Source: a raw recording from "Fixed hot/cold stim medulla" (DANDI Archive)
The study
The authors image the hindbrain of live larval zebrafish while the water flowing past is warmed and cooled, and ask how neurons of the medulla represent hot and cold. Optical planes were recorded one after another, each during its own run of the same roughly 18 min temperature sequence.

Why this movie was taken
It is one of many such recordings, not picked for its content, and may be uneventful. Fish 62, 5 days old, nac -/-; Elavl3-H2B:GCaMP6s; plane index 12, aimed at the medulla, possibly including neighbouring regions. One grey panel: each small spot is a neuronal nucleus, brighter when its neuron is active. 171 frames, 0-1068 s, each a 6.3 s average, so fast events are blurred; 0.893 µm pixels, light smoothing, fixed contrast, no motion or bleaching correction. Speckle is photon noise; focus can drift; orientation may be rotated or mirrored. Approximate temperature: 24.6 °C to 39 s; 20.5 by 87 s; about 24 at 114-143 s; about 28 at 171-204 s; about 30.7 at 227-317 s; cooling to 20.5 by 429 s, 19.4 by 507 s; 24-25 at 561-637 s; about 30 at 675-766 s; 25.7 by 822 s, 24.1 by 887 s; 20.5 by 931 s, 19.4 by 979 s; 26 by 1018 s, then 25-27.

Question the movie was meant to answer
Does fluorescence of nuclei in this plane change with water temperature, and if so where and when?

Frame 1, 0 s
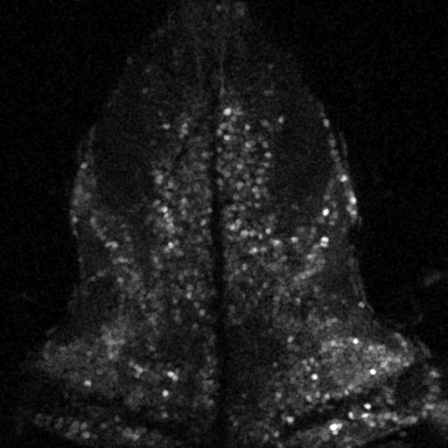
The medulla of this 5-day-old larva is held near its starting temperature of about 24.6 °C, so this frame gives a baseline before the first cooling. Its neurons cluster in columns on both sides of a nucleus-free midline. The large dark lateral territories are probably neuropil and fibre tracts, where H2B-tethered GCaMP6s has no nuclei to label. The hindbrain tapers at one end, presumably toward the spinal cord, and broadens at the other into densely packed nuclei, possibly cerebellum, with another cell band beyond a dark gap.

In larval zebrafish, trigeminal and somatosensory neurons detect skin temperature, and hindbrain circuits transform their signals into activity that can follow temperature or its rate of change and shape swimming. When a neuron fires, calcium enters its nucleus and brightens GCaMP6s over seconds. Warming and cooling will test which cells carry hot, cold or change signals.

At present most nuclei are dim, while scattered cells beside the midline, along the lateral margin and in the broad region are bright. These may be tonically active or simply express more indicator; one frame cannot separate the two. The brighter, crisper nuclei on one side probably reflect a tilted plane sampling different depths, rather than lateralised activity.

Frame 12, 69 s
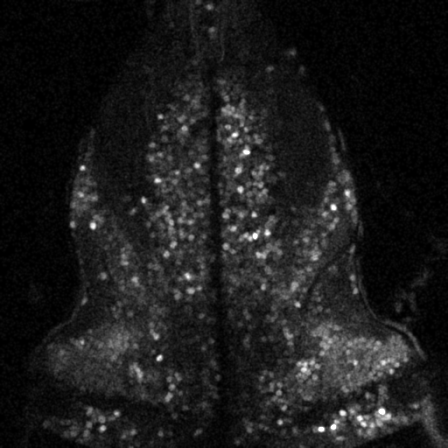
Neurons on both sides of the hindbrain become more active as the water cools, the first candidate cold response. From 13 to 44 s the medullary columns change little. By 57 s, and more clearly at 69 s, with the water cooling toward 20.5 °C, scattered nuclei brighten in both columns, along a lateral margin and in the band beyond the dark gap. A tight cluster at the medial edge of the broad, possibly cerebellar, region lights up between 57 and 69 s, as do a few nuclei beside the midline. Neighbouring bright nuclei hold their places, so firing explains this better than refocusing.

Cooling probably drives these cells through trigeminal or somatosensory input, but swimming or arousal could recruit them too. Many nuclei stay dim, so recruitment is selective. Whether they track cold or falling temperature needs the later steps.

The 0 s frame is a poor baseline: by 13 s the plane had shifted to different nuclei, so 13-38 s serves better.

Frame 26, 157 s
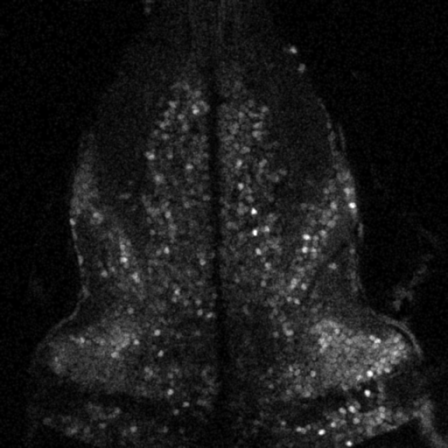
Medullary activity peaks in the coldest water and then collapses as it rewarms. Both columns, the lateral margins and the band beyond the dark gap are brightest between 75 and 94 s, around the 20.5 °C minimum. Warming starts at 87 s, and the band is back to its starting level by 107 s and the columns by 113 s. The band, which changes smoothly, makes this the clearest sign so far of a cold or cooling response that warming ends.

A one-sided chain of medullary neurons behaves differently, but tissue movement interrupts the view. The chain is bright at 94 s, near-absent at 113 s, bright again at 126 and 132 s, dim at 138 s, brightest at 145 s and gone by 151 s, while the water stays near 24 °C. The medial clusters beside the possible cerebellum come and go with it on both sides, and two spots outside the hindbrain's spinal end dim when the columns brighten. The plane is therefore probably flipping between depths, and the chain's disappearances need not mean silence. Its visibility near 24 °C still argues against simple cold coding.

A few lateral nuclei are brighter at 157 s than at 113 s, a tentative warming response.

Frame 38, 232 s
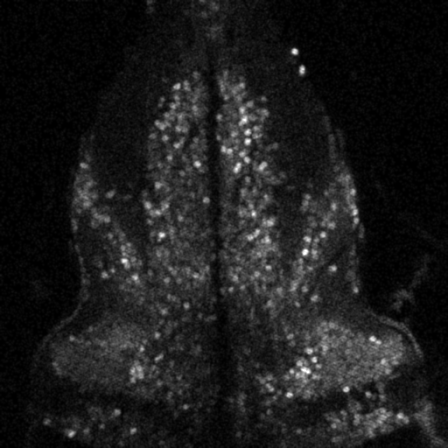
Heating toward about 30.7 °C coincides with a broad, selective rise in the medullary columns, a candidate warm response. Through the 28 °C step, to about 214 s, the columns change only slightly. Nuclei near the midline brighten by 220 s, and by 226 to 232 s many do on both sides, most strongly toward the spinal end of one column. The possible cerebellum and the band beyond the gap do not join in, unlike in the cold. The water is not noxiously hot: larvae of this age begin to avoid water just above 30.5 °C, and speed up only from 34.5 °C (PMC4294643). Warmth could drive these cells through trigeminal or somatosensory input, or a mild aversive state could recruit them. Whether they follow heat or its rise depends on what they do at the steady plateau.

Among the lateral cells I tentatively called warm-responsive, some dim by 232 s and others do not.

Depth confounds the rise. The view changes abruptly between 207 and 239 s, the medial clusters beside the possible cerebellum more than double on both sides within the same three frames, and new nuclei appear near the spinal end. This cluster's comings and goings probably largely reflect depth, and part of the column rise may too.

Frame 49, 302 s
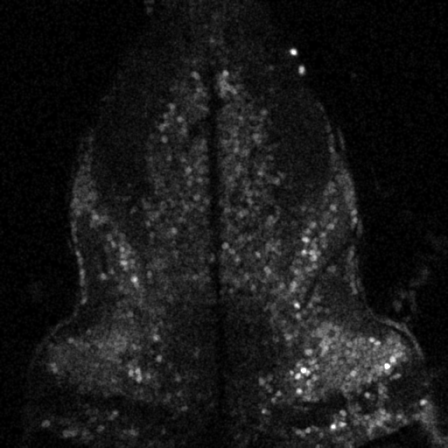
Medullary neurons stay active for about a minute of steady heat, then quiet down, so the heating response is not simply a reaction to rising temperature, but it does not last the whole plateau. After a peak at 245 s the stronger column eases by little more than a tenth and holds that level to 276 s. The weaker column gains slightly between 258 and 276 s, so neither shows a clear second burst. Both fall together at 289 s, when about half their nuclei lose more than 30% of their brightness in a layout that barely changes. That favours falling activity, perhaps from sensory adaptation or growing inhibition.

The low level at 302 s is harder to read. At 295 s the plane jumps for one frame to the view seen around 239 to 270 s, and there the columns look nearly as bright as before. They may therefore be quieter at one depth and still active at another.

Lateral medullary nuclei and cells in the possible cerebellum stay bright through this, which weighs against bleaching and makes them candidates for sustained warm activity, though the lateral strips have begun to fade slightly by 302 s.

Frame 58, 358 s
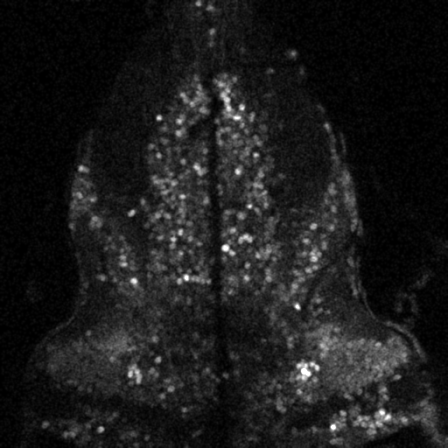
Medullary neurons brighten soon after the water begins to cool from its hot plateau, so these columns are not simply reporting heat. Their onset is unclear because the view flips: the columns are dim at 327, 339 and 352 s but brighter at 333 and 346 s, when the plane shows partly different nuclei. By 358 s both columns are firmly bright, with a transverse row at their broad end among them. The band beyond the dark gap starts to rise in the same frame after staying flat since 302 s. Because that band is little affected by the flips, it supports a real response about 40 s into cooling, near 27 °C. A threshold, slow integration, or swimming that cooling provokes could set this delay. Since the columns also rose with heating, they may signal change rather than temperature.

Two neurons were active before cooling and so were not switched on by it. One beside the midline, already bright at 283 s, brightens again from 302 to 314 s. One between the medulla and the possible cerebellum is bright from 302 s.

The lateral medullary nuclei fade only modestly. Bright cells at the far edge of the possible cerebellum dim by 314 s, in still-hot water, which weakens my sustained-heat reading of them.

New midline nuclei near the spinal end suggest some refocusing too.

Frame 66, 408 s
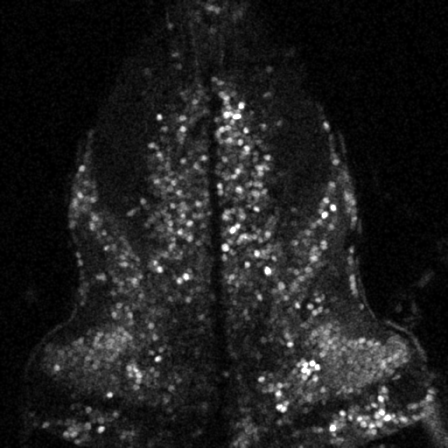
Continued cooling recruits medullary neurons progressively rather than in a burst. The stronger column keeps the level it reached at 358 s and climbs to 402 s, with nuclei brightening from its spinal end down along the midline. The weaker column slips back until about 390 s and then rises as well, though its spinal end stays dim. The view changes smoothly from frame to frame here and many nuclei hold their positions, which supports ongoing firing, driven by falling temperature or by cold itself. A tilted plane may still exaggerate the asymmetry.

Other regions join as the water passes about 23 °C. The band beyond the dark gap climbs steadily, and from 402 s the possible cerebellum begins to brighten on both sides, most clearly by 408 s. A tight group of lateral medullary nuclei, faint at 390 s, is clear at 402 s and brightest at 408 s. Its late onset suggests a cold threshold, but the brightest of these cells was also bright at 13 to 88 s, from about 24.6 °C down, so that cell at least has no fixed threshold near 23 °C.

The midline neuron and the medial cluster stay bright throughout, so neither simply follows temperature. New nuclei appear between the columns and the possible cerebellum, so some refocusing may continue.

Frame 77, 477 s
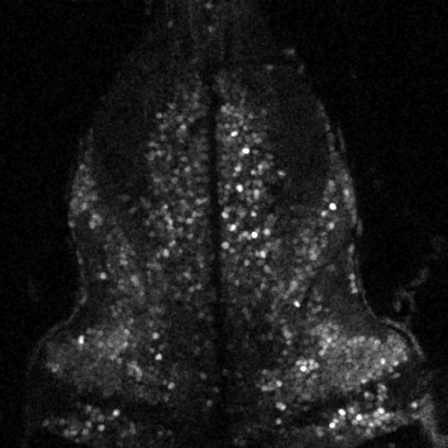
Medullary activity peaks as cooling ends, then settles to a lower level while the water stays near 20 °C, so the cold response has a strong onset and a weaker sustained part. Both columns stay active through 421 to 440 s. The possible cerebellum joins on both sides, rising steadily from 402 s to about 430 s, when its weaker side is nearly twice as bright as at 390 s, and falling most of the way back by 452 to 459 s. The smooth rise over half a minute favours firing over a jump in depth; falling temperature, the arrival of cold or a swim-related state could drive it.

As rapid cooling stops, the stronger column loses much of its spinal-end activity by 452 s, consistent with rate coding or adaptation. The decline is incomplete: by 471 to 477 s, in a view close to that of 25 to 50 s, about a third of column nuclei remain well above that starting level, and the band stays raised. Some neurons therefore continue to report cold.

The lateral group I proposed as having a cold threshold mostly fades from 452 s, leaving one clearly bright at 477 s. The nucleus between the medulla and possible cerebellum is bright too, but it was also bright in hot water at 302 s, so it is not a cold cell.

A diagonal cleft sharpens as cells dim, so depth drift probably contributes.

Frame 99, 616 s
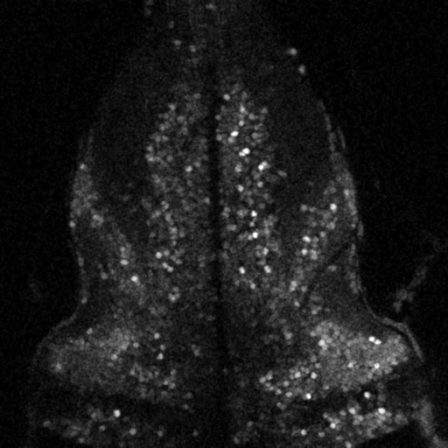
The cold response in the medulla ends as the water rewarms. The columns, medial clusters and band stay above their starting level to about 515 s, with a modest rise at 490 to 509 s partly due to a view change. They then fall, reaching their lowest by 540 to 547 s as the water passes 22 °C. Rewarming itself brings no broad rise. The lateral nucleus dims by about 530 s, consistent with cold-leaning activity. The nucleus between medulla and possible cerebellum also fades, but its earlier brightness in hot water rules out simple cold coding.

From 553 to 616 s, near 24 °C, the columns seem to flash repeatedly, bright at 553, 565, 578, 591 and 609 s and dim in between. Tissue movement explains this better than bursts of firing. Both columns and both medial clusters switch together, while two spots outside the hindbrain's spinal end, several lateral nuclei and some cells in the possible cerebellum switch the opposite way. The plane is probably alternating between two depths every 12 to 18 s, perhaps with small movements of the fish. The chain seen at 126 to 145 s, at a similar temperature, appears only in the bright view, so its neurons may fire steadily near 24 °C at a depth sampled intermittently.

Lateral neighbours that brighten at 572 and 616 s belong to the other view, so a warming response is unproven.

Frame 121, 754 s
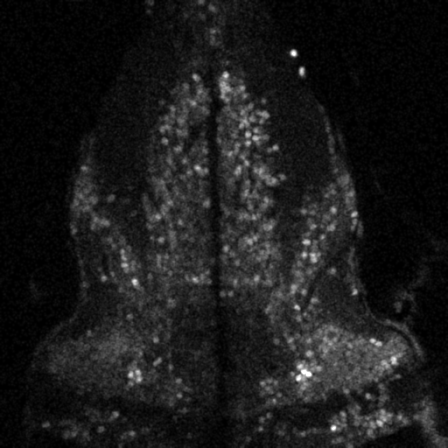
Heating to about 30 °C again coincides with activity in the lateral medullary nuclei and, later, in the columns. The columns stop flipping between bright and dim by 641 s and stay quiet as the water warms. Lateral nuclei of the weaker side brighten smoothly, by roughly a fifth between about 600 and 660 s. They had hardly changed during the flips, so firing explains this better than refocusing. In the stronger half, the compact lateral group was already visible in one of the two views near 24 °C, so its brightness is less telling. Most stay bright into the plateau, but the weaker side has faded slightly by 754 s, so heat may raise ongoing activity without holding it.

The columns brighten for one frame at 697 s, dim at 704 s, and are strongly bright from 716 s, especially toward the spinal end of one. This is 20 to 40 s after the water reached 30 °C, later than in the first heating but otherwise similar, so a warm response recurs. Slow integration, swimming or arousal could explain the delay.

The medial clusters return from about 672 s, before the columns, and the view at 716 s resembles that of the first hot plateau. Temperature-linked depth shift may therefore shape both column rises.

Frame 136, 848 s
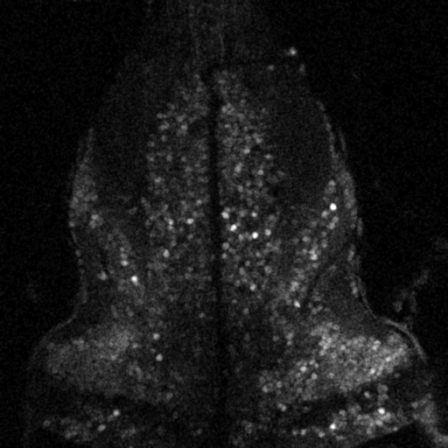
Medullary neurons on both sides become broadly active again as the water cools from its second hot plateau, repeating the first cooling response. Apart from a group beside the midline, the columns are dim at 779 and 785 s. Nuclei beside the midline at the broad end light up at 792 s and both columns peak at 798 s, about 32 s after cooling began and near 27.6 °C. The band beyond the gap rises in the same frame. The first cooling gave a similar delay and temperature, which suggests a threshold or slow integration, though cooling could instead provoke swimming. Activity eases from 817 s and fades by 848 s, as cooling slows.

The response is smaller than the one that ended the first long cooling. The water falls at a similar rate, about 0.08 °C per second, but stops near 25.7 °C; the band rises about a third as much and the possible cerebellum does not join at all. Falling temperature alone therefore does not account for the larger response near 20.5 °C, which probably needs cold itself.

A few neurons beside the midline and one lateral medullary nucleus, bright from about 804 s, outlast the burst. Most lateral nuclei fade only modestly, so heat is not required to keep them active.

The medial clusters and transverse row vanish by 848 s, so depth drift probably exaggerates the final decline.

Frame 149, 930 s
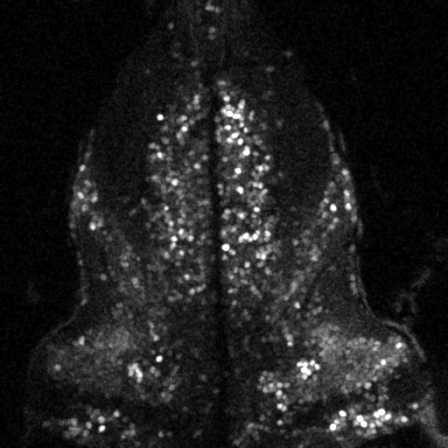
Medullary neurons on both sides become strongly active as the water cools toward 20.5 °C, another broad rise during cooling. The columns stay quiet from 848 to 892 s, while the water drifts slowly to about 24 °C. They recruit modestly by 905 to 917 s and surge by 930 s, most densely at the spinal end of one column. Many nuclei hold their positions as they brighten, which favours firing. Fast cooling, or swimming and arousal it provokes, probably drives them. Lateral-margin nuclei and the band beyond the dark gap also brighten, much as in the first cooling, strengthening the case for a recurring cooling-linked ensemble.

Several nuclei in the diagonal lateral strips, including one bright at 848 s, dim meanwhile, as warm-preferring cells would. The isolated lateral nucleus bright since 804 s persists, so it does not simply follow cooling rate.

The medial clusters return by 930 s, but new spinal-end nuclei appear by 917 s, so refocusing probably inflates the surge.

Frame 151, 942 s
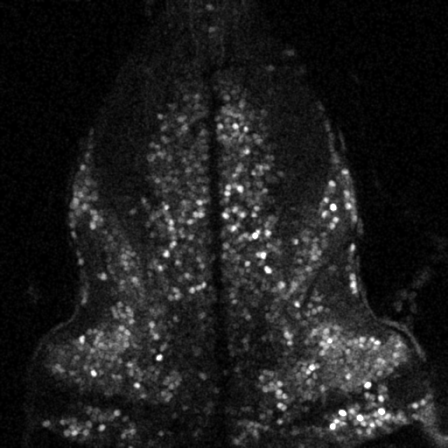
Medullary activity shifts as the water reaches about 20.5 °C and cooling slows: the spinal-end neurons of the stronger column remain bright at 936 s but mostly fade by 942 s, while neurons farther along both columns, beside the midline, are brighter. Waning rate-of-change drive could explain the fading, but the tissue probably also moved in depth. The medial clusters ease at 936 s and are much weaker by 942 s, and many possible cerebellar nuclei sharpen out of a diffuse glow on both sides. Nuclei beyond the spinal end vanish too, so this is an exchange of cells rather than a simple fall in activity.

The possible cerebellum brightens sharply at 936 s, before most of the column loss. Depth and firing cannot be separated here, but the same region rose smoothly over half a minute when the water last reached this temperature, near 430 s. A cerebellar response to reaching cold is therefore plausible.

A bright lateral nucleus in the stronger half and much of the band beyond the gap stay bright through the shift, as sustained cold activity would, although two frames into the cold cannot establish it. The nucleus between medulla and possible cerebellum stays bright as well, but it was bright in hot water earlier and so does not report cold.

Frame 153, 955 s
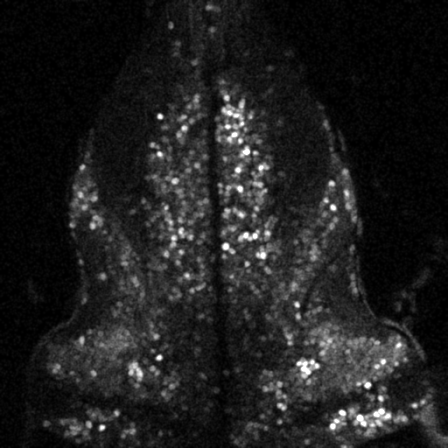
Spinal-end neurons of the stronger column are bright again at 955 s, as the water cools slowly from 20.5 toward 19.4 °C, but tissue movement probably explains much of their return. Medullary activity barely changes from 942 to 949 s, apart from slight dimming of a few nuclei. By 955 s the spinal-end group brightens, both medial clusters reappear, new nuclei show beyond the spinal end and the possible cerebellum turns diffuse. This reverses the shift at 942 s, so the fading I partly attributed to waning rate-of-change drive now looks mainly like a change of depth. These spinal-end cells may have stayed active out of view, although a new burst or swim could also have contributed.

Several mid-column nuclei remain identifiable and bright in both views, and the band beyond the gap stays bright, so some activity does persist into the cold. The bright lateral nucleus in the stronger half stays bright across the jump, though slightly less so, and remains a sustained-cold candidate.

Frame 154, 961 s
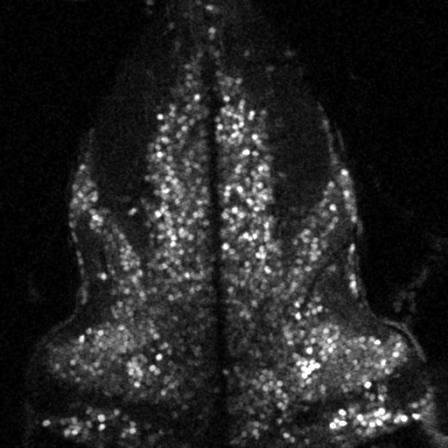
Many more medullary neurons become visible on both sides as the water cools slowly toward 19.4 °C, in the brightest frame of the recording so far; a change of depth and a brief rise in activity probably both contribute. Within one frame, dim nuclei fill in throughout both columns, especially the weaker one, along the diagonal lateral strips and in the possible cerebellum. New nuclei also extend the columns toward the spinal end and sharpen their lateral edges. The medial clusters remain while individual cerebellar nuclei reappear, so the frame combines features of the two earlier views at nearly full brightness. Averaging two depths would have diluted each set, so the plane is more likely resting at an intermediate depth that catches both.

Firing may have risen too: every region brightens, including the band beyond the gap and both lateral strips, as a swim or arousal event in the cold would produce. Several mid-column neurons hold their places and stay bright, including one beside the midline. Yet the spinal-end group of the stronger column gains little and some of its cells dim, so this is not a uniform surge.

The lateral strips' return in cold water weakens my suggestion at 930 s that their dimming reflected a preference for warmth.

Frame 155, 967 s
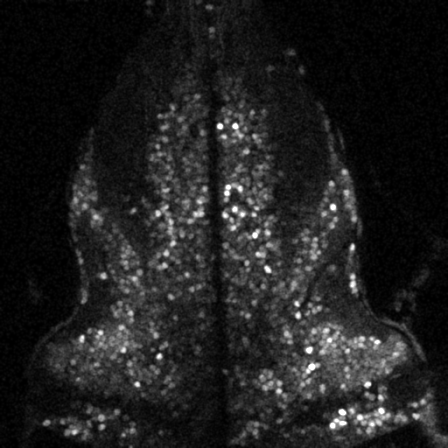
Most medullary neurons dim together as the water nears 19.4 °C, partly because the plane has slipped back toward the depth seen at 942 s rather than because the network has fallen silent. Within one frame both columns fade, the medial clusters weaken sharply and cells beyond the spinal end disappear, while cerebellar nuclei stay distinct. The layout now matches 942 to 949 s better than it matches 955 s. The columns lose about half of their excess over the level near 24 °C, which nuclear GCaMP6s could also do within 6 s if a brief burst at 961 s had ended, so the crowded view may have been a passing depth, a burst, or both.

Against that shared dimming, some neurons stay bright: a mid-column group beside the midline in the stronger half, with weaker partners across the midline, and two spinal-end nuclei that stand out more than before. These are probably still firing in the cold, though better focus could sharpen them.

The lateral nucleus in the stronger half stays bright in this view as in the last ones, which keeps it a sustained-cold candidate.

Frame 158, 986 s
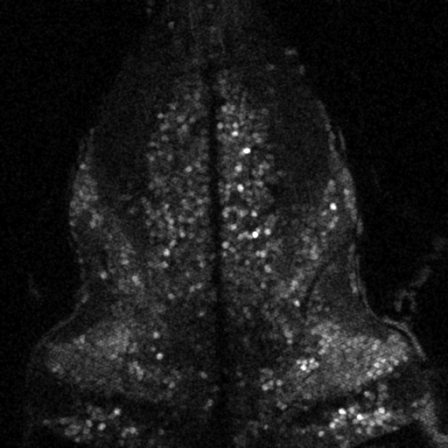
Medullary neurons quiet on both sides as the water reaches its coldest point, about 19.4 °C, and rewarming begins, so most of them do not hold their peak activity in steady cold. By 974 s many column nuclei dim in place, with the layout little changed, which fits falling activity and nuclear calcium decay as cooling slows. The fall is incomplete: at 980 to 986 s the columns are still brighter than in the similar view near 24 °C before this cooling, so a minority of cells keep some cold activity. The pair of bright spinal-end neurons holds through 974 s, weakens by 980 s and is much dimmer by 986 s, so sustained cold activity there is unlikely unless focus removed it.

From 980 s depth clouds the reading: possible cerebellar nuclei blur into a diffuse glow, a tight medial cluster reappears, and two nuclei stand out in the stronger column. I would not call those cells rewarming responses yet.

The lateral nucleus in the stronger half and one mid-column neuron stay bright throughout. Both were also bright near 24.6 °C at the start and dim in hot water, so they are better described as quieted by warmth than as switched on by cold. The coming warming can test whether they switch off.

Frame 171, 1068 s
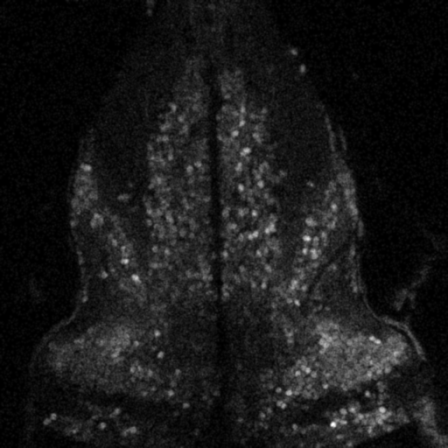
Rewarming from 19.4 to about 26 °C ends the medullary cold response. Both columns, the lateral margins and the band beyond the dark gap fall to near their lowest levels by 1005 to 1012 s, and no broad surge follows, so warming itself excites few cells in this plane. The medial clusters vanish and the two spots outside the spinal end return at 1005 s, so a depth shift accompanies the fall.

The lateral nucleus in the stronger half dims by 999 s and only partly recovers at about 1043 to 1055 s, as the water cools a little, consistent with a cell that warming quiets. The nucleus between medulla and possible cerebellum fades steadily, while a neighbour beside it brightens briefly at 999 s, probably as focus moves.

A compact group of lateral medullary nuclei in the stronger half emerges over 1005 to 1024 s and remains visible to 1068 s. Its persistence makes a warm preference plausible, but these nuclei also belong to the view that rewarming brings into focus, so it is not proven.

The stronger column brightens slightly at 1055 s, near the end of a gentle cooling from 26.6 to 25.3 °C, and fades by 1062 s; the other column does not follow. A cooling response, a swim or a change of view could explain it. Its mid-column neuron dims at 999 s, then is bright again at 1011 and 1055 s, so it is not cold-specific.

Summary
In zebrafish larvae of this age, water above about 30.5 °C or below about 24.5 °C is avoided (PMC4294643), so this sequence crosses both edges of the preferred range. The medulla responded most strongly at the cold edge. Both columns, the lateral margins and the band beyond the dark gap brightened each time the water fell below roughly 23 °C (69-94, 396-440, 905-961 s), and the possible cerebellum joined, most clearly at 402-434 s and around 936 s. Activity peaked as cooling ended, partly adapted, kept a weaker tail through the cold holds, and collapsed on rewarming (107-113, 521-547, 986-1012 s).

Smaller rises followed heating to about 30 °C (226, 716 s) and the start of cooling from hot water (358, 798 s). Depth shifts repeatedly exchanged sets of nuclei. The flashes at 553-628 s, near 24 °C, were mainly alternation between two views, not bursts of firing.

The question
Yes, fluorescence changes with temperature, most reliably with cold. In similar views, about a third of column nuclei at 471-484 s were at least 1.4 times as bright as at 25-50 s, against 4% at 867-892 s, back near 24 °C. The band changes smoothly, so it supports the cold response best. Cooling rates were all about 0.08-0.09 °C per second, yet only the cooling phases that reached 20.5 °C gave the large response, so rate alone does not explain it. Other planes of this fish and one plane of another fish brightened in the same three cold phases.

The column response to heating occurred twice but coincided with view changes. Lateral nuclei of the weaker side, brightening at about 600-660 s, are candidate warm cells; those of the stronger half depend on the view. Unrecorded swimming also limits firm tuning claims, though free larvae of this age hardly change speed in cool water (PMC4294643).

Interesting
1. Both rises on leaving hot water are clear in the band about 32-41 s after cooling began, near 27 °C, and the columns are firmly bright by then. This could mean a threshold, slow integration or a behavioural trigger. Confidence is moderate in the timing, low in the mechanism, because the first onset was obscured by view flips. Varying cooling speed and starting temperature while recording tail movement would separate these.

2. One lateral nucleus and one mid-column neuron are bright near 24.6 °C and in the cold but dim on the hot plateaus. The lateral nucleus also dims within about 15 s of each rewarming from cold (101, 528, 993 s). They may be quieted by warmth rather than excited by cold. Confidence is low to moderate, since rewarming also moves the plane. A calcium-insensitive nuclear marker would test it.

3. Two bright spots beside the hindbrain's spinal end are strong on the hot plateaus, but also return during rewarming while the water is still near 22-24 °C (113, 547 s), and dim whenever the columns flash. They probably report depth rather than heat. The hindbrain also slides by up to about 4 µm in a similar pattern during both temperature cycles, so the movement is probably tied to the stimulus. Fast volumetric imaging would separate it from activity.

